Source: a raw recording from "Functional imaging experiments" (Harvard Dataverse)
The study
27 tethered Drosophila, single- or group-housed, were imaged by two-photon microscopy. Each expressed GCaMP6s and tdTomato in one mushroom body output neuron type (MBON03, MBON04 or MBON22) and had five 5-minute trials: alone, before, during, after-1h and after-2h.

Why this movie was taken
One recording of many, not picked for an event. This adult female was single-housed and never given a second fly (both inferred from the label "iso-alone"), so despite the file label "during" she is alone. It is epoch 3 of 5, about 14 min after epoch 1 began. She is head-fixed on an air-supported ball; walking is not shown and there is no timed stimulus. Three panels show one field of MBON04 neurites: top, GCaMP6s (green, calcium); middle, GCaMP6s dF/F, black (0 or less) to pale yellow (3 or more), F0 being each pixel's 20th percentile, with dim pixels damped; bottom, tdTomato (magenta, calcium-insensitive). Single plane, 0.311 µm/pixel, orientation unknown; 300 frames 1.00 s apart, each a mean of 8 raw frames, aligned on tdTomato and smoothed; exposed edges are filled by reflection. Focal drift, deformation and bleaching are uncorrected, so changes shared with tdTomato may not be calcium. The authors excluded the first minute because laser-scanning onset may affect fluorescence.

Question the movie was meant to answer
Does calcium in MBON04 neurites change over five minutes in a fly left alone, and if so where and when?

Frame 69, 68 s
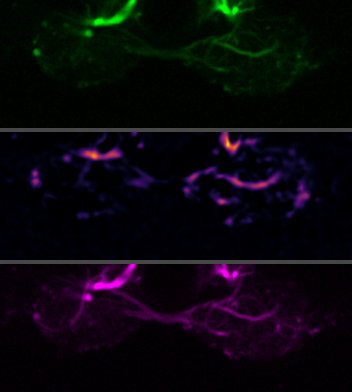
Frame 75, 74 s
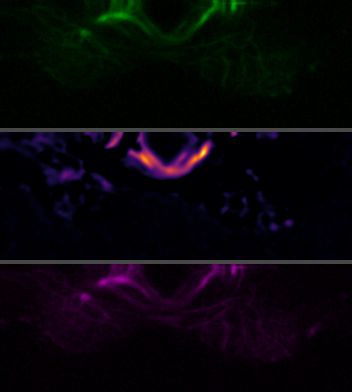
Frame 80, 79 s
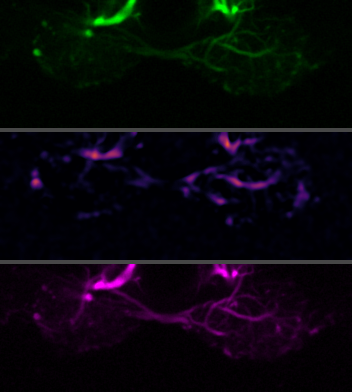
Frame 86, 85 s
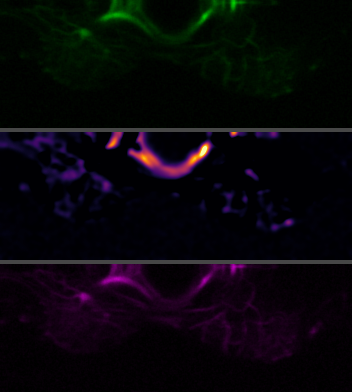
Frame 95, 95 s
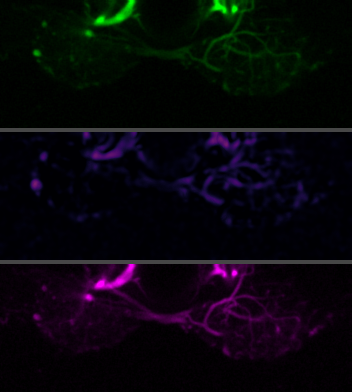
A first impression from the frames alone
MBON04 calcium is low while the brain jumps often and high while it moves gently. Seen: during the quiet level (about 60-118 s) the brain jumps abruptly about 19 times a minute. Jumps are less frequent in the second quiet stretch (210-243 s, 7 a minute) and rare in the two raised stretches (about 2 a minute). Inference: one behavioural or internal state, such as struggling or proboscis and abdomen pumping versus calm walking or rest, may set both brain motion and MBON04 output. In other work this neuron promotes wakefulness and avoidance, so raised calcium in the mechanically calmer brain is not the obvious direction. The fly's other recordings show the tendency unevenly (clear in two, weak or absent in two), so confidence is low to moderate.

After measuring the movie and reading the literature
Calcium is lower while the brain slowly rocks
In one fly left alone, calcium in output neurons of the brain's memory centre was about a fifth lower while the brain slowly rocked between two positions than when the rocking weakened, a link seen in four of its five recordings; the cause is unknown.

The decisive tests could not be run: walking, heart, abdomen and proboscis are not shown, and only one fly could be opened. What follows is a co-variation in one animal whose cause is unknown.

MBON04 belongs to a group of mushroom body output neurons that keep flies awake when activated (PMC4273436). The first reader saw its calcium low while the brain jumped. In the main movie this is right: 18.6 and 7.5 jumps a minute in the quiet stretches, 1.6 and 2.3 in the raised ones, with G/R 0.705 and 0.719 against 0.792 and 0.817. Between frames at the same plane, GCaMP is about 17-19% brighter in the raised state and tdTomato nearly unchanged, in both arbors and the bridge.

The description needs correcting. Many jumps are flanks of a slow alternation between two brain positions, with a period of 12-14 s in three quiet stretches (two in this movie, one in E2). In the three matching raised stretches the excursion halves or more and periodicity is not significant, once only just (p 0.0505). E2 shows the clearest switch: three minutes of rocking, a brief blurred movement, then arbor G/R rising from about 0.58 to 0.84 in four seconds.

Amplitude and calcium are negatively correlated in all five sessions, but only three strongly (r -0.66, -0.84, -0.81, -0.42, -0.41). A matched-plane comparison favours the link in four of five (+0.08 to +0.13), with E4 at +0.03; 30 of 40 half-minute blocks fit, E4 at chance with 4 of 8. Against it: E4 has a rhythmic stretch without low G/R and a low-calcium stretch with a static plane; E5 keeps most of its rocking in the raised half; the original jump measure fails in E4 and E5; amplitude was chosen after seeing that.

Could processing make it? Alignment hides in-plane shifts, the single plane turns depth into brightness, and 1 s averaging of 8 Hz frames could in principle alias a movement near 8 Hz; movements of 1-4 Hz would be averaged and blurred, whereas the quiet frames are sharp (inference). The dF/F baseline is not involved, since I used G/R from the displayed panels, whose 8-bit clipping was masked or under 0.2%. Depth explains part of the link (mean r -0.63 to -0.47 after regression) but not the matched-plane difference.

Rest versus arousal is my preferred reading, at about even odds. Periodic heart reversal with abdominal pumping, known in mosquitoes, is one possible drive and untested. Brain activity rising with walking is already known. What remains new is the pairing of slow brain displacement with MBON04 calcium, not found in print; the source paper itself was not found.

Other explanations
1. Focal depth (about 0.1). For: plane PCs correlate with G/R within sessions (|r| up to 0.55), E5 shows G/R peaks at plane extremes, and depth regression weakens the link (mean -0.63 to -0.47). Against: matched-plane differences remain in 4 of 5 sessions, with red unchanged in E3. E1's matched frames differ in red by +0.096, so its control is weaker.
2. Coincidence of slow drifts (about 0.15). For: one fly, 1-4 transitions per session, unrelated session pairings reach r -0.54. Against: pooled phase-randomised p<0.0005 and mismatched mean +0.06.
3. Struggling versus calm walking, as first proposed (about 0.15). For: abrupt jumps. Against: 12-14 s periodicity and two positions. Needs the ball record; not testable here.
4. Proboscis-extension bouts in sleep (about 0.1): single-extension intervals are mostly under 1.8 s (PMC10881036); bouts could still match.
5. Non-calcium GCaMP change such as pH (about 0.05): untested; a smaller change in the tract than in the arbors argues against uniform gain.

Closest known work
Nearest opened: PMC4273436 (passages): activating glutamatergic M4/M6 MBONs including beta'2mp_bilateral promotes wakefulness and avoidance. Same: cell group and a link to arousal. Differs: manipulation, no spontaneous calcium or brain motion. Left as new: spontaneous MBON04 calcium going with slow brain displacement, in one fly.
PMC4637407 (passages): wake-promoting dopamine neurons excite this MBON group; evoked only.
PMC10168698 (passages; abstract) and PMC6395010 (abstract; passage): activity changes globally with walking; not this neuron, no slow brain displacement. PMC6395010 removes the pulsatile muscle-16 piece in preparation.
PMC5732226 (review passages): spontaneous mushroom body dopamine activity follows locomotor state.
PMC2944847 (passages): mosquito heart reverses 19.2 times/min (full cycle about 6 s) with linked abdominal contractions, and cites Wasserthal 2007 for Drosophila (not opened). No brain or neurons.
PMC10881036 (passages): rhythmic proboscis extensions in sleeping tethered flies; no MBON.

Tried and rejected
In-plane shift from mirrored edges: unreliable, so rigid translation, already removed by alignment, was not measured. Unsmoothed jump measure vs G/R: r -0.17, -0.22, -0.20, +0.03, +0.11. Smoothed jump measure: -0.51, -0.80, -0.67, +0.02, -0.17; it fails in E4 and E5, so the first reader's own jump measure repeats in 2 of 4 other movies. Plane amplitude was chosen after that, a post hoc choice. No consistent lead or lag. 30 s block-to-block changes had opposite sign in 24 of 35, but 7 of 7 only in E3. Sharpness: no change at matched plane in E3 and +0.03 in E2. Failed script rerun. Reads without use; a check concerned larvae. No other fly.

